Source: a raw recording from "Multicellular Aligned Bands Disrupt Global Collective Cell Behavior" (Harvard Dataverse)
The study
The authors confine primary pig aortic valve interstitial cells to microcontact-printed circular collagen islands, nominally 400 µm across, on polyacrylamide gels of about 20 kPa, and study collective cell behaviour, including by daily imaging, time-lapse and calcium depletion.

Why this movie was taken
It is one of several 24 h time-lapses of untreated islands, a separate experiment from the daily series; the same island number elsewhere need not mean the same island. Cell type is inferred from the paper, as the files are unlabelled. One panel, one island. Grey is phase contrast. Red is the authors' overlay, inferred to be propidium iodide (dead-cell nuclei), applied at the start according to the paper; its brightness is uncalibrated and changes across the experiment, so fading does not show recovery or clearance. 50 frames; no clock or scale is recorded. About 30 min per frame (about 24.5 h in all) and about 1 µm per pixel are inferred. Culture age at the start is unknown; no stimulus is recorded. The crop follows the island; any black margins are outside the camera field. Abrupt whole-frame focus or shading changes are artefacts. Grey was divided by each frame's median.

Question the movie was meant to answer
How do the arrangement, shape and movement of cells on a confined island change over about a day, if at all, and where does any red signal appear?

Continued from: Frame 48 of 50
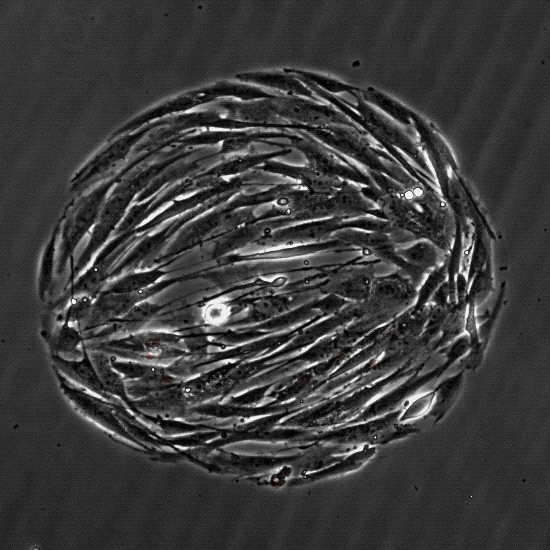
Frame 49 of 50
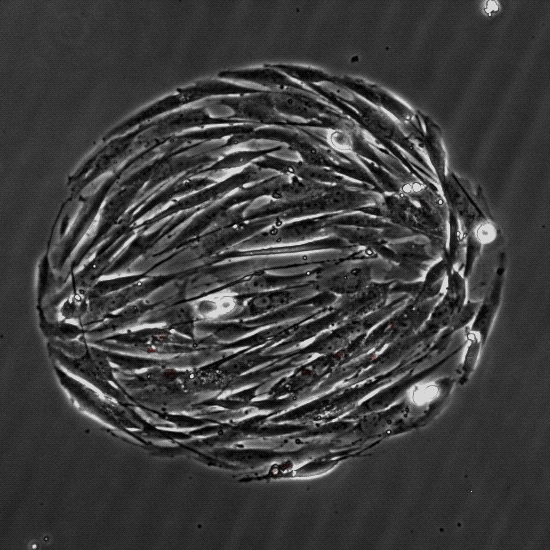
The late rounded cells proceed to division, now well supported at both sites. Within half an hour the left-central sphere becomes two touching bodies, one already flatter, and the lower-right diamond becomes two bright lobes. Neither takes up visible propidium iodide, and the pace fits a cleavage furrow closing under actomyosin contraction.

Another cell contracts in the upper-right interior, its curled outline leaving mitotic entry uncertain. A sphere also appears at the right rim, where a tapered spindle ended; it could be rounding for mitosis, detaching, or a loose cell that settled there.

Beside it, hub spindles draw into a tight strand and bare substrate widens toward the rim, probably through pulling on their shared anchorage. Top tips advance counterclockwise and a right-margin process climbs the same way, but a bottom cell withdraws its counterclockwise end, leaving thin fibres, while a dark process appears on its clockwise side. Rim polarity therefore remains individual. The small spheres beside the hub stay unspread.

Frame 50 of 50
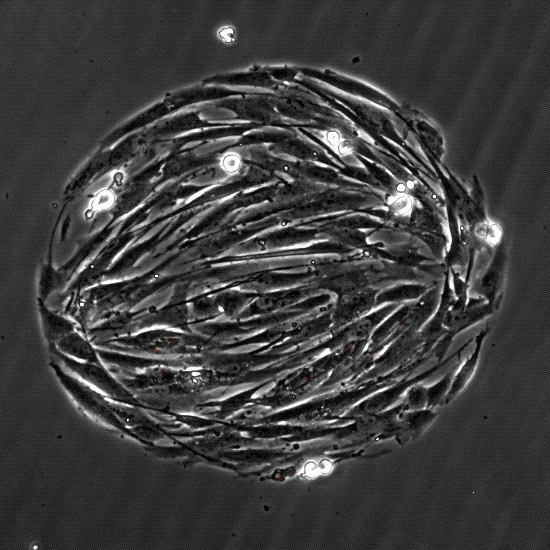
Mitosis now runs at several sites at once, and it settles two open cases. The right-rim sphere becomes two touching lobes and the curled upper-right cell two small round bodies, so both were probably dividing, not detaching. The bottom cell also becomes a refractile pair beside the old propidium iodide-marked material. I therefore correct my polarity reading there: its withdrawal was probably pre-mitotic retraction.

The previous left-central and lower-right pairs flatten into dark, spread cells, rebuilding adhesions within half an hour. New rounding appears in the upper-left interior and beside the hub's small spheres, which remain unspread. A third rounded cell, near the upper-left rim, carries knobs at both ends, so blebbing is possible.

Top tips still advance counterclockwise, while several interior marked bodies slide toward the right hub. No clear new propidium iodide spot appears. Over the day, division, migration and local repair reshuffled cells while rim alignment and the right convergence persisted and an opposite left convergence formed; weak dye limits any conclusion about late death.

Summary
Valvular interstitial cells grip a collagen disc through adhesions and contract with actomyosin, so the boundary probably guides their long axes. At the start, tangential spindles lined the rim, broad cells occupied the left interior, and bare gaps remained. Spindles already converged at the right within the first hour and tapered tightly there by about 6.5 h. An opposite left convergence was recognisable by about 11 h and clear by 16 h, so it formed during filming. By 24.5 h the interior was fuller and mostly aligned spindles.

This order emerged while individual cells kept changing. From about 3 h, cells repeatedly rounded, formed paired lobes and respread along their neighbours, usually within an hour or so, most likely dividing. Rim cells moved mainly counterclockwise, fastest near 11–12 h at about 9 µm per hour and almost stalled around 20–22 h; some opposed them, and interior cells slid both ways. Gaps opened and closed locally. One cell beside the right hub rounded for hours, then fragmented from about 18 to 20.5 h, probably by apoptosis.

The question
The movie answers arrangement, shape and movement clearly for this island, but death only partly. Rim alignment lasts throughout, while broad interior cells give way to packed spindles arching between two convergences (frames 1, 14, 23, 40, 50). Movement is a counterclockwise rim bias totalling about 64 µm along the edge, with individual reversals and bidirectional interior sliding (frames 9–33, 40–50), not rigid rotation. Three sister islands shared no common direction, so this sense is not a rule.

Propidium iodide marks about ten sites at the start, mainly in the lower half and at the rim. One lower mark vanishes by frame 2 as another appears about 70 µm away, which could be transport or a new mark. Afterwards the ten sites move but none is clearly lost or gained. Signal nearly vanishes in frames 21–25, in the same frames as on the sister islands, so that is not biology; it returns weakly from frame 26 at ten matching sites. Later deaths may be missed.

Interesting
First, cells converge tightly at two opposite sites, where wedges of bare substrate open and one neighbour fragments. Spindle-shaped cells in discs elsewhere form two such defects, and in some cell populations defects can induce apoptosis [PMC8767198]. The convergences are certain; that they concentrate tension and promote cell loss here is a guess from one cell. Traction microscopy with a caspase reporter, across many islands, would test it.

Second, rounding comes in bursts: about six sites are rounded or paired at 8, 20 and 24.5 h, with few between. Several are probably mitoses, but the knobbed upper-left cell in frame 50 could be blebbing. Partial synchrony or chance could explain this; a histone reporter and comparison with randomised division times would decide.

Third, propidium iodide-marked bodies travel with spread cells. A marked rounded cell at the right rim flattens by frame 2; its mark climbs the rim, and a mark, probably the same one, sits in a spread hub cell to the end. The travel is well supported, the cause uncertain: carried debris, engulfment, of which fibroblasts are capable [PMC5712531], or dye in surviving cells. Confocal imaging with a membrane label, a fresh viability dye and a phagocytosis inhibitor could separate these.

